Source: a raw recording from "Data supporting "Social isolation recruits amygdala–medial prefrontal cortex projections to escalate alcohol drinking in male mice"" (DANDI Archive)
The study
The authors image neurons of the basolateral amygdala or medial prefrontal cortex in male mice, before or during social isolation, in drinking and social tasks. They ask how isolation and the amygdala-prefrontal pathway affect alcohol drinking and neural responses to alcohol and social contact.

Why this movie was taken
It is one of many raw recordings, not chosen for what it shows, and may be uneventful. Freely moving male mouse Cohort9-M4-3 (P82), before isolation, basolateral amygdala, head-mounted one-photon miniscope through an implanted GRIN lens. GCaMP7f brightens when a neuron is active. Left: background-filtered fluorescence. Right: rise above each pixel's 25th percentile in this clip (a difference, not dF/F). Trial 9 of 30, with 15% alcohol and water both offered. The clip runs 0 to 59.7 s in 200 frames, about 0.3 s apart, each averaging 3 raw frames. Cue light at 9.8 s signals about a minute of access. Alcohol licks: 2 at 31.0-31.3 s, 2 at 45.1-45.4 s. Water licks: 1 at 16.4 s, 1 at 56.6 s. Contrast is fixed; motion and bleaching are uncorrected, so shifts can produce paired bright and dark marks at right. Scale not recorded; the view may be rotated or mirrored.

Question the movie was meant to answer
Does fluorescence in the field change around the cue or the alcohol and water licks, and if so when and where?

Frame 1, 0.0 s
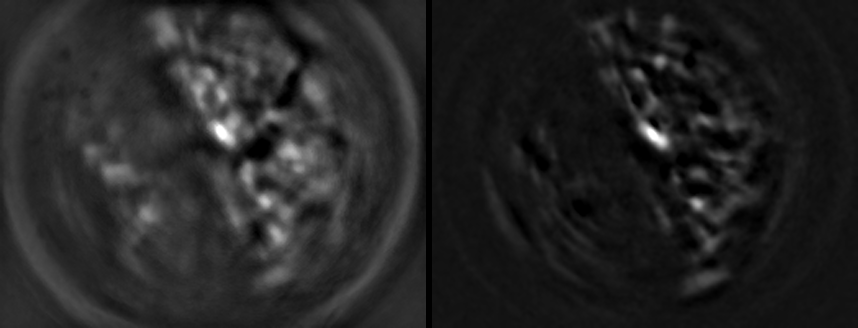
The basolateral amygdala holds mostly glutamatergic projection neurons, restrained by local interneurons, and from other work its cells respond to cues, tastes, rewards and threats and send that information to targets including the prefrontal cortex. When such a neuron fires a burst, calcium enters through voltage-gated channels and GCaMP7f brightens within a fraction of a second, then dims as calcium is pumped out, so brightness reports recent spiking only indirectly. This trial asks whether these neurons respond when the cue announces access and when the mouse licks alcohol or water.

About 10 s before the cue, the population is already unevenly active. Labelled cells crowd one side of the lens, crossed by a dark branching band that is probably a blood vessel absorbing light, while only a few dim cells lie on the opposite side. One elongated spot on the inner edge of the crowded region stands far above its own low level, probably one neuron, or two touching ones, in a calcium transient unrelated to any recorded lick or cue. The weaker bright and dark pairs elsewhere, including arcs near the lens rim, suggest that the tissue is displaced from its usual position, so they cannot be counted as firing, and displacement may exaggerate the bright spot too.

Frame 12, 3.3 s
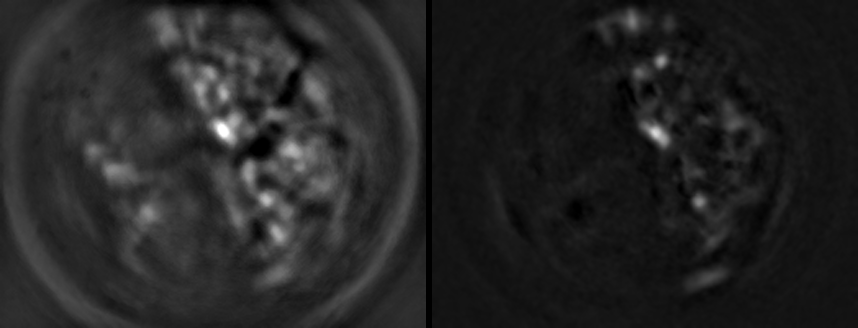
The elongated spot on the inner edge of the crowded region, probably one neuron or two touching ones, holds its calcium high for the whole interval, dimming only modestly by 3.3 s. GCaMP7f usually fades within about a second of a brief burst, so this neuron is probably still firing repeatedly rather than recovering from one discharge.

The bright and dark pairs around it weaken at 0.6 s, return by 1.8 s and are mostly gone at 3.3 s, including the arcs at the lens rim. That rhythm fits tissue moving back and forth as the mouse moves its head. Because the spot outlasts these swings, displacement cannot explain most of its signal. Two smaller round spots, one on either side of it along the cell band, also persist and are probably modestly active cells, although slow drift or bleaching could contribute to a steady rise. With no cue or lick yet, this is ongoing activity in a few cells, and no population-wide change is seen.

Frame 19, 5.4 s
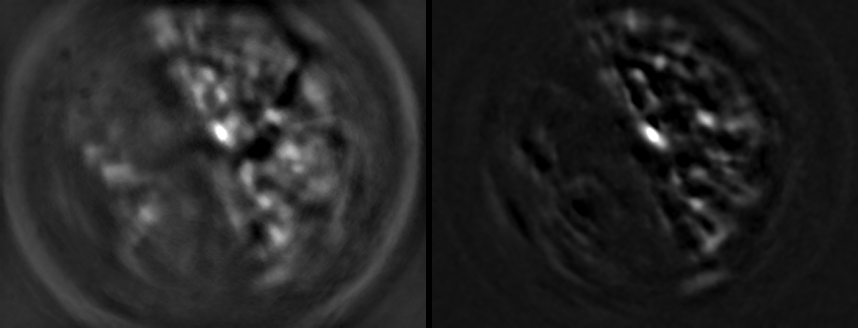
Two further basolateral amygdala neurons become active here, still more than 4 s before the cue. One lies deeper in the crowded region, beside the dark vessel-like band: barely above its own low level at 3.3 s, it emerges by 3.6-3.9 s and climbs until about 5.1-5.4 s. The other is one of two neighbouring round spots farther along the inner edge. It is already rising at 3.3 s, peaks near 3.9 s at about twice its earlier signal, then eases. Both rises remain once the tissue's shift is allowed for, so displacement does not explain them. The longer climb suggests calcium adding up across repeated spikes or bursts, whereas the shorter step could be one burst.

The elongated neuron on the inner edge holds a steady high level, consistent with continued firing. Its apparent gain by 5.4 s is mostly displacement, because streaks and dark edges appear across the field at once as the tissue shifts. Activity remains sparse rather than population-wide.

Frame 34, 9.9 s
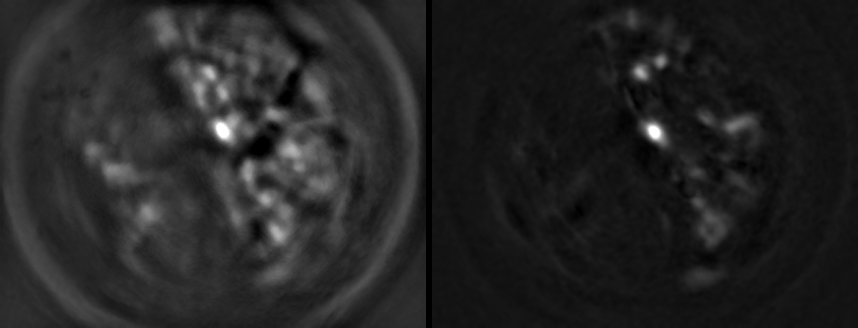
The inner-edge neuron that peaked near 3.9 s fires again just before the cue. This round spot, one of a neighbouring pair, has sunk back by 8.1 s, rises from 8.4 s, more than doubles by 9.0 s and is still bright at 9.9 s, when the paired marks of displacement have largely gone. Because its rise starts about 1.4 s before the light, the cue cannot have triggered it. A forked streak on the rimward side of the vessel-like band also climbs gently from about 8.7 s, perhaps an out-of-focus cell or process. The elongated spot keeps its calcium high, strengthening slightly by 8.4-9.0 s, so that neuron has probably been firing repeatedly for nearly 10 s.

The neuron beside the vessel-like band fades gradually and is faint by 9.9 s, as calcium is cleared, though some of its earlier brightness was displacement. The tissue stayed shifted from 5.4 to 9.0 s, perhaps with a held head posture, then settled by 9.9 s. That frame is only 0.1 s after cue onset, too early to judge a cue response, and activity remains sparse.

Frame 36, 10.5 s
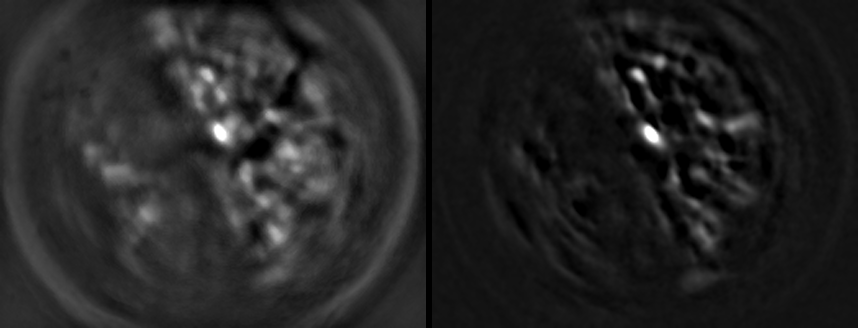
The basolateral amygdala shows no clear population response in the first 0.7 s after the cue. In other work, amygdala neurons can respond to sensory cues within a few tenths of a second, and GCaMP7f would report a strong burst nearly as quickly. Yet at 10.2 s, 0.4 s after the light, the field looks almost the same as at 9.9 s, which argues against a strong, fast response in many cells. It does not exclude a weak or delayed one, or a diffuse rise, which the background filtering would remove. The elongated spot and the neighbouring round pair keep their calcium high, carrying on activity that began before the cue. The forked streak rimward of the vessel-like band gains a little more, continuing its climb from before the light.

At 10.5 s, bright and dark pairs appear across the whole field and at the lens rim while the cells shift slightly together, so the tissue has moved. The mouse may have turned its head toward the light, though it had moved before the cue too. A small spot beside the vessel-like band brightens slightly, but this shift could account for much of it and could hide a weak cue response.

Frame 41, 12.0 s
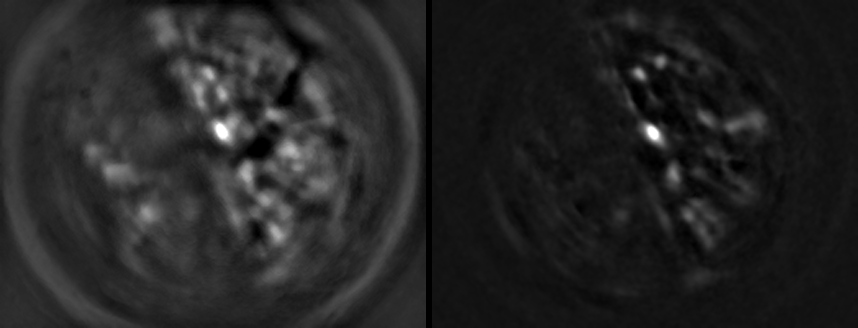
Two basolateral amygdala neurons become active shortly after the cue, although there is still no population-wide response by 2.2 s. The first is the round spot just beyond the elongated one, which was near its low level when the light came on. It rises from about 11.1 s, 1.3 s after the cue, and is clear by 12.0 s. A second spot farther along that side of the crowded region starts by about 11.1 s and climbs in parallel. Both keep rising while the bright and dark pairs weaken, the opposite of what displacement would do, so this is probably calcium from new firing. A faint, blurred spot on the sparse side also emerges by 11.1 s and fades by about 12 s, perhaps a weak transient in an out-of-focus neuron.

These starts may reflect the cue, orienting or the start of approach, but cells also switch on at other times, so one trial cannot tell.

The small spot beside the vessel-like band loses most of its extra brightness as the tissue settles, supporting displacement as the main cause of its jump at 10.5 s. The elongated neuron stays bright, and the round pair begins to fade.

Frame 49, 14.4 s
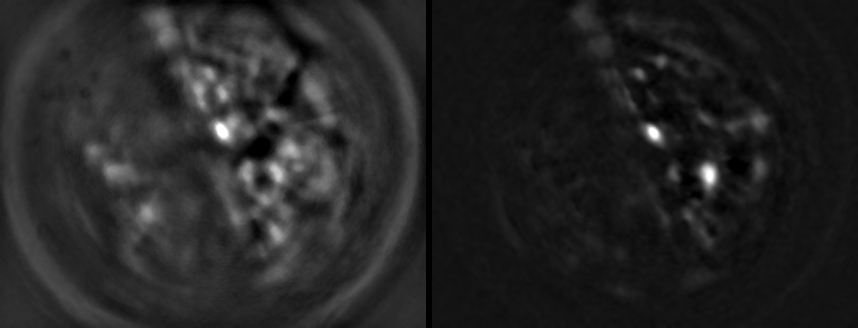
Another basolateral amygdala neuron, deeper in the crowded region beside the round spot just beyond the elongated one, becomes strongly active about 3 s after the cue and 2 s before the first water lick. It is barely visible at 12.3 s, emerges at 12.9 s and climbs until it rivals the elongated spot at 14.4 s. Because it keeps rising through 13.5 s, when the paired displacement marks are weak, and also stands out as a new bright cell in the filtered image, this is very probably real calcium. A climb of about 1.5 s suggests spikes or bursts adding up. The delay makes a direct response to cue onset less likely; it might accompany approach to the spouts, but one event cannot show that.

The elongated neuron stays bright, while the neighbouring round spot fades, consistent with calcium clearing. Blurred patches at the far end of the inner edge brighten by 14.1-14.4 s, perhaps from out-of-focus cells or tissue shift. Activity remains sparse.

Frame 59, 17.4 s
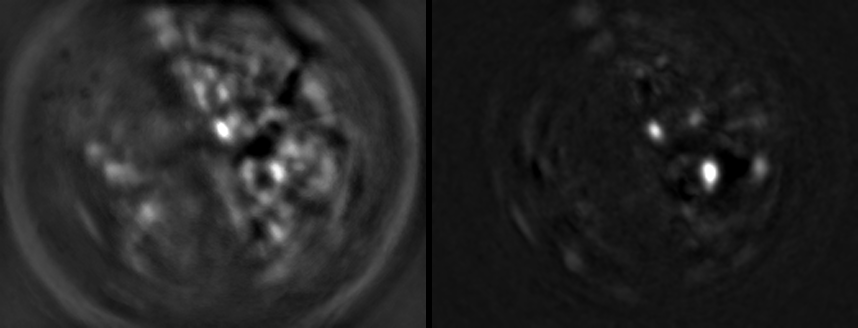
One basolateral amygdala neuron brightens abruptly at the first water lick. This spot beside the vessel-like band, on the elongated cell's side of the neuron active near 5 s, is near its low level at 15.9 s, barely higher at 16.2 s, clear at 16.5 s and brightest at 16.8 s, then slightly dimmer. The lick is at 16.4 s, the tissue is fairly still, and the jump remains once small shifts are allowed for, so a calcium transient timed to the lick is likely. Taste, tongue movement or chance could explain it, and a single lick cannot separate them.

The neuron that became active after the cue reaches its peak around 15.9-16.2 s, just before the lick, and starts to fall by 16.5 s. Its seemingly steady core is only display saturation. Its 3 s rise precedes the lick, so water contact did not start it; firing during approach is possible. The darkening around it is probably the background filter's response to a bright cell, not inhibition. A neighbour toward the rim has risen alongside it since about 13.5 s and peaks near 15.9 s, also before contact. The elongated neuron dims modestly, and no population-wide response to water appears.

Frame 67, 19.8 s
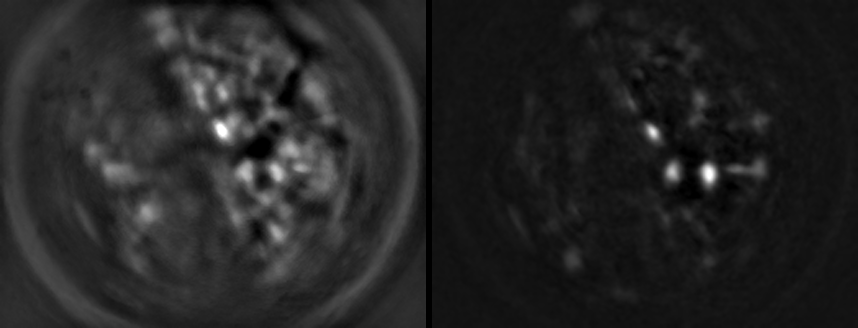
New firing begins in two amygdala neurons about 2 s after the water lick while earlier ones fade. The round spot beyond the elongated cell, which rose after the cue and had faded, brightens again from about 18.3 s and climbs through 19.8 s, also in the filtered image. A thin streak between the large bright neuron and the rimward spot rises from the same moment. The rimward spot is dimming meanwhile, so the streak is probably a separate cell or process. Displacement is weak for most of this time, so renewed calcium entry is likely, and the delay argues against a direct response to water contact.

The neuron that became active after the cue keeps losing calcium, as it has since about 16.5 s, though it remains high. Such a slow decline could mean firing that tapers, or slow clearance of a large calcium load. The streak's rise fills much of the dark zone beside this cell.

Beside the vessel-like band, the spot that jumped at the lick declines slowly, while a second, blurred spot next to it climbs from about 17.4 s to 19.5 s. The combined patch therefore outlasts the lick without showing that the first cell kept firing.

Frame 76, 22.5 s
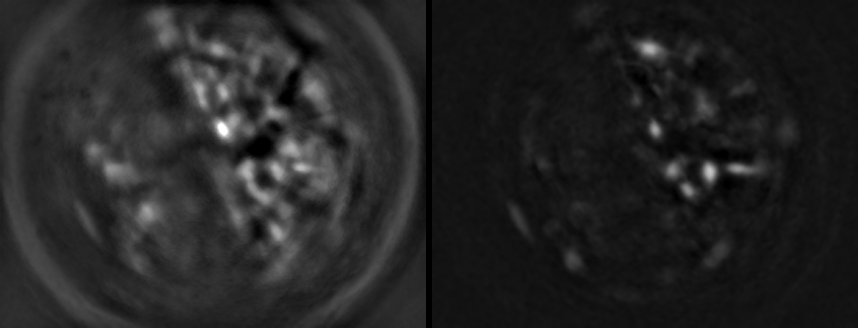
Activity keeps changing hands among a few amygdala neurons, 4-6 s after the water lick and more than 8 s before any alcohol lick, so neither explains it directly. A small cell between the two bright round neurons, on their far side from the elongated one, is faint at 20.4 s, distinct by 21.0 s when displacement is weak, and still bright at 22.5 s. A broader spot at the far end of the crowded region appears by 21.6 s and climbs through 22.5 s, also in the filtered image. Both probably report new firing, the second perhaps from a slightly out-of-focus neuron. Beside the vessel-like band, the neuron active near 5 s also brightens modestly again by about 21 s.

The neuron that became active after the cue continues its slow decline, and its inner neighbour dims after about 20.7 s. The elongated neuron shrinks sharply by 22.5 s, but the tissue shifts then, so how much is lost calcium is unclear. The streak peaks near 21.3 s as the rimward spot goes on fading, which again marks it as a separate cell or process.

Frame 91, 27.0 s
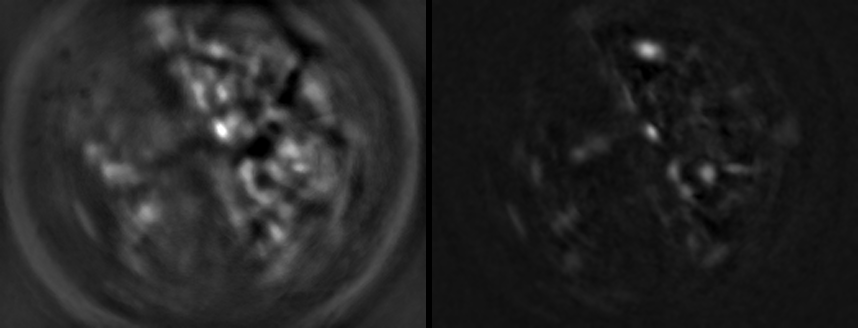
The neuron at the far end of the crowded region reaches its calcium peak around 23.4-24.0 s, then loses signal slowly and is still bright at 27.0 s. The three clustered round cells also dim together over seconds. Because several cells fall at similarly slow rates, the tails may reflect slow clearance of a large calcium load as much as tapering firing. A spot rimward of the cluster behaves differently: it rises from about 22.5 s, peaks at 23.7 s and halves within about 2 s. It does not follow the tissue shift, so it is probably a short burst, and it shows that a small signal can clear quickly here. The elongated neuron stays small but visible, supporting a real loss of calcium since its earlier peak.

On the sparse side, two adjoining blurred patches brighten, one from about 24.0 s and the other in steps near 23.7 and 26.1 s, each followed by slower decline. Steps of that kind fit calcium transients in out-of-focus neurons better than a slow change in absorption, although a vessel-like band runs nearby. With the first alcohol lick still 4 s away, activity remains sparse.

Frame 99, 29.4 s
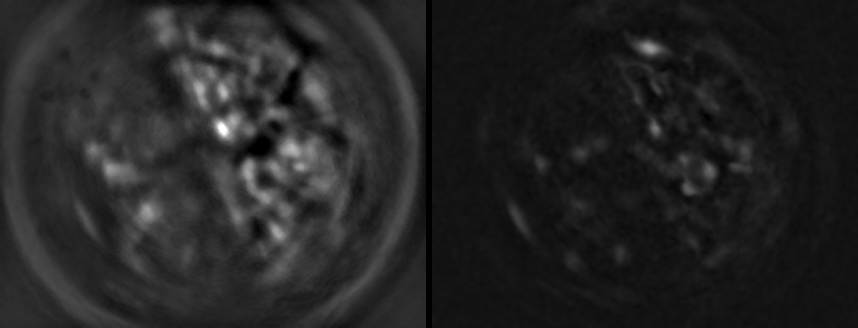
Basolateral amygdala activity continues to wind down in most of the previously active cells, with the first alcohol lick still 1.6 s away at 29.4 s. The neuron at the far end of the crowded region loses calcium slowly but remains the strongest signal, about 6 s past its peak; tapering firing and slow calcium clearance fit this equally well. The elongated neuron and the inner round cell of the cluster dim mostly between 27.0 and 27.9 s, then hold a low level. Because the tissue also settles then, not all of that drop is lost calcium. The small middle cell holds steady, and the neuron that became active after the cue fades only slightly.

One small, blurred spot on the sparse side, far from the cluster, is new by 28.5 s and persists through 29.4 s. Displacement is weak at 29.1 s, so this may be a modest transient in an out-of-focus neuron. A patch beside the rimward streak starts to rise at about 29.1 s and is clearer at 29.4 s. The rise remains once small shifts are allowed for, so a neuron is probably becoming active about 2 s before the lick. No population-wide rise anticipates the lick so far.

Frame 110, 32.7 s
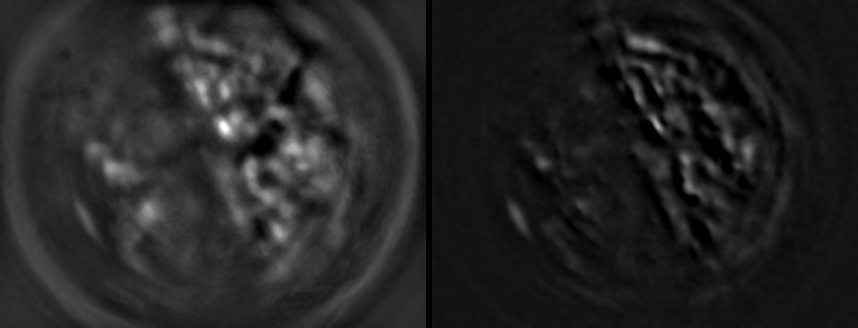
Two basolateral amygdala neurons are rising before the first alcohol licks. The patch beside the rimward streak strengthens at 30.0 s and is at its height by 30.6-30.9 s. The neuron beside the vessel-like band, the same one that was active near 5 s, starts at about 30.0 s and peaks around 31.2-31.5 s. Both rises begin before the lick at 31.0 s, so alcohol contact did not start them. They may accompany approach or licking movements, and the licks could have added to the second cell's peak, but one bout cannot separate these from coincidence. Both then dim.

Two weaker changes follow contact. A faint blurred patch on the inner edge, beyond the elongated cell, rises at 31.2-31.5 s, and a spot at the end of the inner edge begins to rise at 32.1 s, about 1 s after the licks. Either could be a lick-related cell, but the second grows as the tissue starts to move.

The far-end neuron stays bright and the cluster remains low. No population-wide response appears through 32.1 s; at 32.7 s strong paired marks across the crowded region show tissue displacement, which could hide later changes.

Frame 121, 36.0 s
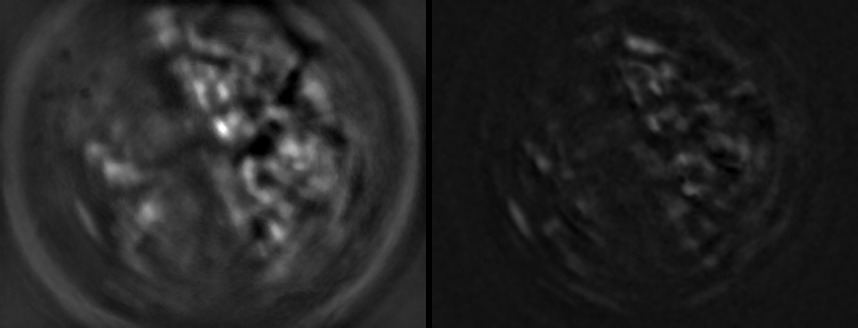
A few amygdala neurons become active during the movement that follows the first alcohol licks, and no population-wide rise is seen 4-5 s after them. Strong paired bright and dark marks persist from 32.7 to 34.8 s, easing only briefly around 33.9 s, then mostly collapse by 35.4 s across many cells at once. Calcium clearance would not erase bright and dark marks together, so most of this change is tissue returning toward its usual position, perhaps as the mouse changed head posture.

Once that has settled, some signals remain above their level before the movement. At the end of the crowded region, the far-end neuron keeps declining while a smaller neighbour on the inner edge, rising since about 32.1 s, stays raised; together they make the patch look broad and steady. Another spot between these and the vessel-like band rose at about the same time and also persists. A faint patch on the rimward side of the band climbs from 33.0 to about 34 s and remains at 36.0 s. These may be cells responding after alcohol or during the movement, but one bout cannot decide, and brief responses could have been missed. The elongated and clustered cells retain only low signals.

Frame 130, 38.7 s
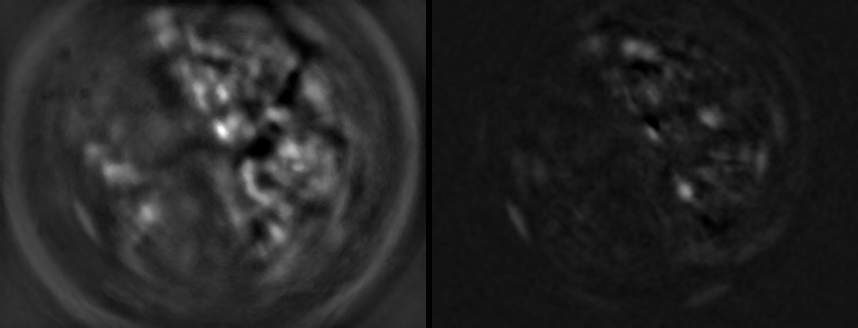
Three basolateral amygdala neurons increase their firing near 38 s, about 7 s after the first alcohol licks and more than 6 s before the next, so none looks like a direct lick response. Two have been active before. The broad patch between branches of the vessel-like band, raised just before the first licks, is faint at 37.2-37.8 s and clear by 38.4 s. The compact spot across the band is the small middle cell of the cluster that first lit up near 20 s; it has stayed weakly raised and brightens from 38.4 s. A third spot at the end of the inner edge, distinct from the one that rose after the licks, steps up at 38.7 s. The first two rises start while displacement marks are weak, which favours calcium entry from new spiking. The gains at 38.7 s are less certain, because a sharp bright and dark pair at a resting bright cell shows the tissue shifting again.

A patch near the rim also rises slowly from about 35.4 to 37.2 s, probably another active cell. The calm from 36.6 to 37.8 s reveals no delayed population-wide response to alcohol.

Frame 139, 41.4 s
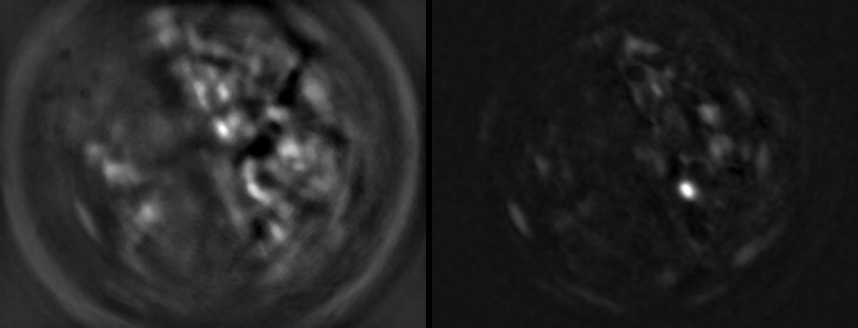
The compact neuron across the vessel-like band fires much more strongly, becoming the dominant calcium signal in this stretch of amygdala and far exceeding its first episode near 20 s. It keeps its 38.7 s brightness at 39.0 s, when the sharp displacement pair has gone, so that earlier gain was mostly real. It then climbs steadily to a peak at about 40.5 s and declines by 41.4 s, also standing out in the filtered image; the flat top at right is close to display saturation rather than a true plateau. A climb of about 2 s suggests a train of spikes or bursts adding up, with slower clearance afterwards.

The broad patch between the vessel branches peaks around 39.6-40.5 s, then dims, as if its firing slowed. A narrow spot on its rimward side appears by 40.2 s and is fading by 41.4 s, perhaps a brief transient. A blurred round patch deeper in the crowded region emerges at about 40.2 s and strengthens through 41.4 s, probably an out-of-focus neuron becoming active.

All this starts well after the first alcohol licks and nearly 4 s or more before the next, with no population-wide rise.

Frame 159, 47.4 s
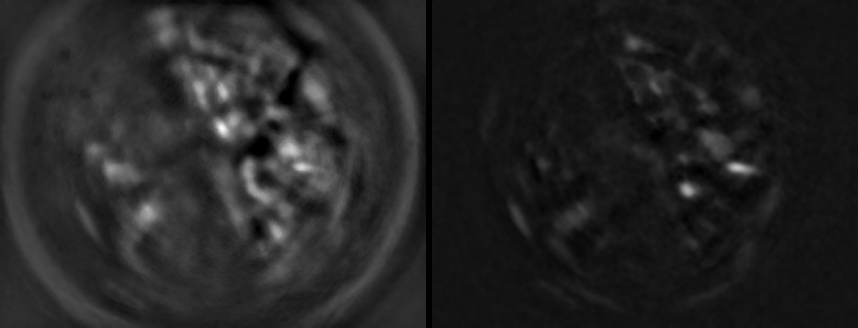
A basolateral amygdala neuron or process becomes active just before the second alcohol bout. This narrow, elongated structure, rimward of the compact neuron, is the streak that was active near 21 s. It is at rest at 44.1 s, clearly rising by 44.7 s and higher at 45.0 s, before the first lick at 45.1 s, then climbs at a steady rate to 47.4 s, also in the filtered image. Alcohol contact therefore did not start it, and its climb shows no step at the licks. The rise could accompany approach to the spout, or be coincidental. A small spot at the end of the inner edge, the one that rose about 1 s after the first licks, also steps up at 44.4-44.7 s. Its rises fall near both bouts but at different times relative to licking, so it is not tightly locked to contact.

The compact neuron loses calcium steadily from before the licks, without an obvious step at them. The blurred patch between vessel branches fades, while the deeper one peaks near 42.9 s, dims to about 46.5 s and begins to rise again by 47.4 s. On the sparse side, a patch over a resting bright cell jumps at 47.1-47.4 s. No population-wide response to alcohol appears.

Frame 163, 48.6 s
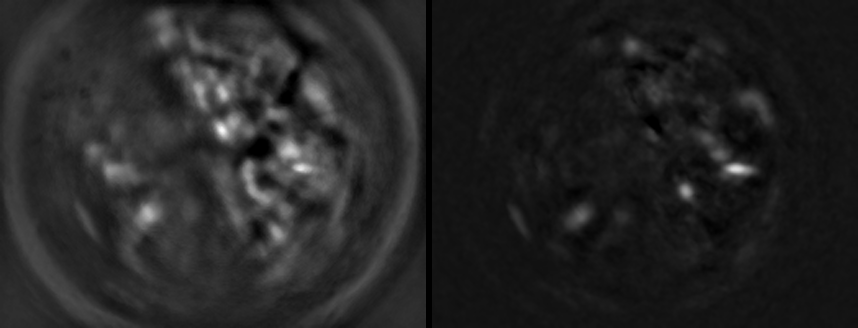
The narrow, elongated neuron or process reaches its calcium peak at about 48.0-48.3 s, 3 s after the second alcohol bout. It stays bright as the displacement marks change around it, including at 48.3 s when they ease, so the signal is real; a climb of more than 3 s suggests repeated spiking that outlasts alcohol contact. The compact neuron keeps fading slowly.

The deeper blurred patch peaks again at about 48.0 s, then narrows into two lobes. Its second rise remains once small shifts are allowed for, so modest renewed firing is likely, although tissue movement changes its shape and the lobes may be two neighbouring cells. On the sparse side, the patch over a resting bright cell completes a sharp rise within about 1 s, by 48.0 s, and persists. That speed, with no dark partner, favours a calcium transient in a somewhat blurred neuron. A patch across the vessel-like band grows steadily through 48.6 s. It looks like an arc along a resting bright area's edge, but its climb does not follow the small shifts, so a neuron near the lens edge is probably becoming active. No population-wide response emerges.

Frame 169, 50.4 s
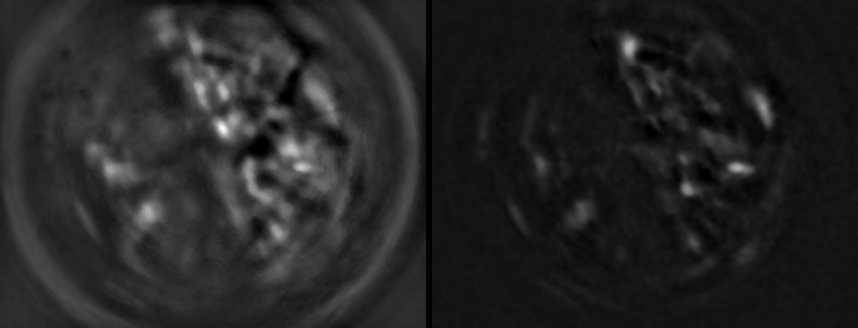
A basolateral amygdala neuron at the end of the inner edge farthest from the narrow, elongated cell fires strongly 3-5 s after the second alcohol bout. It is the cell that stepped up more weakly near 38.7 s. Its spot is faint at 48.6 s and climbs steadily to 50.1 s, including at 49.5-49.8 s, when displacement marks are weak. A rise of more than a second suggests calcium adding up across repeated spikes, and the delay argues against a direct response to alcohol contact.

The arc across the vessel-like band climbs over the same seconds, to more than twice its 48.6 s level by 50.4 s. The tissue moves much less than this change would need, and the climb is smooth, so it is probably calcium in a neuron near the lens edge. Fainter arcs at the rim and a small patch on the sparse side could still be movement. The narrow neuron or process dims from about 48.6 s and the compact neuron declines slightly, as calcium is cleared. Widespread paired marks at 50.4 s show another shift, and no population-wide rise is apparent.

